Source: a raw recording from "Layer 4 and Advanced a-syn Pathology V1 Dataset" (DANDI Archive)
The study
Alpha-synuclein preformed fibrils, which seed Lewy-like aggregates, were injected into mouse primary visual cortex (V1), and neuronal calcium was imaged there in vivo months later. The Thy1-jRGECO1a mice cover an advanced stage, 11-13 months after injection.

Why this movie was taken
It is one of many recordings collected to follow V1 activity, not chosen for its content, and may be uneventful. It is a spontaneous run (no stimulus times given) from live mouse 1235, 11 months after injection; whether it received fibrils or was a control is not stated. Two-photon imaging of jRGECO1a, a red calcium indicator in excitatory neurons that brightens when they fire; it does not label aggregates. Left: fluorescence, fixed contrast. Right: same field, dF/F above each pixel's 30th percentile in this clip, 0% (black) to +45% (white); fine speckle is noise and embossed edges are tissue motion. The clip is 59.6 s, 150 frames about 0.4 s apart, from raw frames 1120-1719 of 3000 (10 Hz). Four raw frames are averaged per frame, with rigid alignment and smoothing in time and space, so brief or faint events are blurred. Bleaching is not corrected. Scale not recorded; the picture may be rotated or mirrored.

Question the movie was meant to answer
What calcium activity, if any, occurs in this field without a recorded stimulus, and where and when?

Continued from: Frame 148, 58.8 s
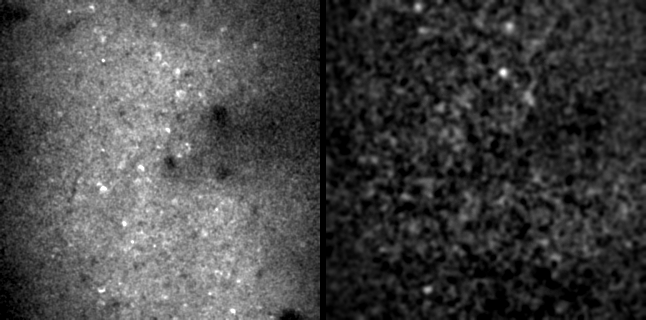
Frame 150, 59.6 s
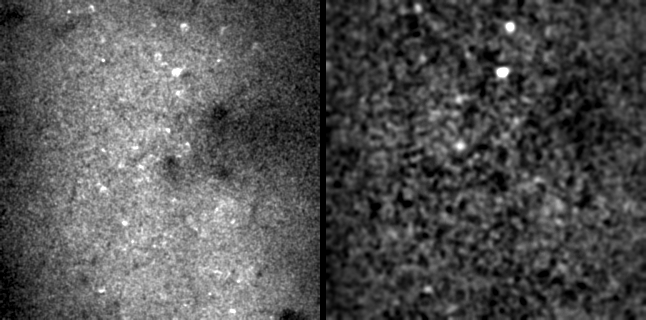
A strong shared event is still under way when the clip ends, with somatic activity concentrated in a few upper neurons. Neuropil calcium climbs to about 10% above baseline at 59.2 s across the upper, middle and lower field, second only to the first event in this minute, which fits widespread synaptic input. The soma below and right of the ring-shaped cell stays at the display ceiling through 59.6 s, and the neuron near the upper edge, weaker at 58.8 s, is equally bright by 59.2 s. Continued spiking is probably adding calcium faster than pumps clear it.

Small sites left of the central vessel also emerge at 59.2 s and strengthen, perhaps later recruits, while the lower-left neuron dims slightly by 59.6 s. The forked signal fades within 0.8 s without a clear link to a firing soma, so its dendritic origin remains unproven.

Tissue outlines are steady at 59.2 s, so displacement is an unlikely source of this rise. The grainier last frame, probably from less temporal smoothing, makes the final 0.4 s uncertain, and the clip does not show how the event ends.

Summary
Excitatory neurons in this patch of visual cortex stayed mostly quiet but fired in sparse, brief bouts. Spikes admit calcium, jRGECO1a brightens, and pumps and buffers then clear it. I counted about thirteen loosely shared events, with neuropil peaks near 4.4, 7.6, 10.4, 13.2, 16.8, 22, 25.6, 36.4, 39.6-42, 44.4, 46.8, 54 and 59 s; the weaker ones are uncertain. In most, neuropil calcium rose by about 5-13% broadly or regionally while a few scattered somata brightened at staggered times, which fits shared synaptic input bringing selected cells to threshold. Many transients faded within about a second.

Between events, single neurons sometimes fired while the neuropil was dark, as near 7.2, 15.2, 29.6 and 34.8 s. Recruits changed between events, though some returned: the soma just below the ring-shaped cell was strongly active in about eleven bouts. The tissue shifted, probably in depth, at about 3.6-8, 20.4-28, 35.2-37 and 46.4-48 s. A lower-left neuron lit up with the longest shift and stayed bright from about 20.4 to 29 s, so its signal mixes firing with focus. At the end a strong event was still under way.

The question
The movie answers partly. Spontaneous activity clearly occurs as scattered soma-sized transients throughout the clip. The strongest evidence is bright cells in stable tissue: a lower-right neuron from 16.8 to 19.2 s, the soma below the ring-shaped cell at 29.6, 40.8 and 55.2 s, another lower-right neuron at 42.4 s and two upper neurons at 59.2 s.

About half of the shared neuropil rises, near 10.4, 16.8, 39.6, 44.4, 54 and 59 s, came with steady tissue outlines and are probably real network events. Those near 4.4, 36.4 and 46.8 s began with a shift and are less certain in size. Spike counts, onset order below 0.4 s and causes cannot be read. Nothing here shows an effect of alpha-synuclein, since treatment is unknown and aggregates are unlabelled.

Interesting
1. The lower-left neuron was bright for over eight seconds. It brightened with the tissue shift, as it had near 4 s and did again near 47 s, so displacement probably inflated it; but it stayed bright at 28.8 s, after the tissue had returned, and was only weakly raised during the shift near 36 s. Firing and focus probably both contribute, with moderate confidence. A calcium-independent structural marker would separate them, and aggregate staining of the same cell would test a link to pathology.

2. Shared events recruited different cells, often in sequence, as at 25.2-26.4 and 39.6-42.4 s, while the soma below the ring-shaped cell recurred in many. A few excitable cells within flexible ensembles could explain this. Confidence is moderate. Fast volumetric imaging over longer runs would test whether ensembles repeat beyond chance.

3. Some of the largest changes began with a tissue shift, and many others did not. A movement or arousal change could both drive cortex and displace it, and axial motion alone can alter fluorescence (PMC7318612). In other work, fibril-injected mice showed enhanced cortical responses to whisking (PMC8643497), so recording whisking, running and pupil size would show whether these bouts are movement-linked. Confidence in that link is low here, because behaviour is not recorded.

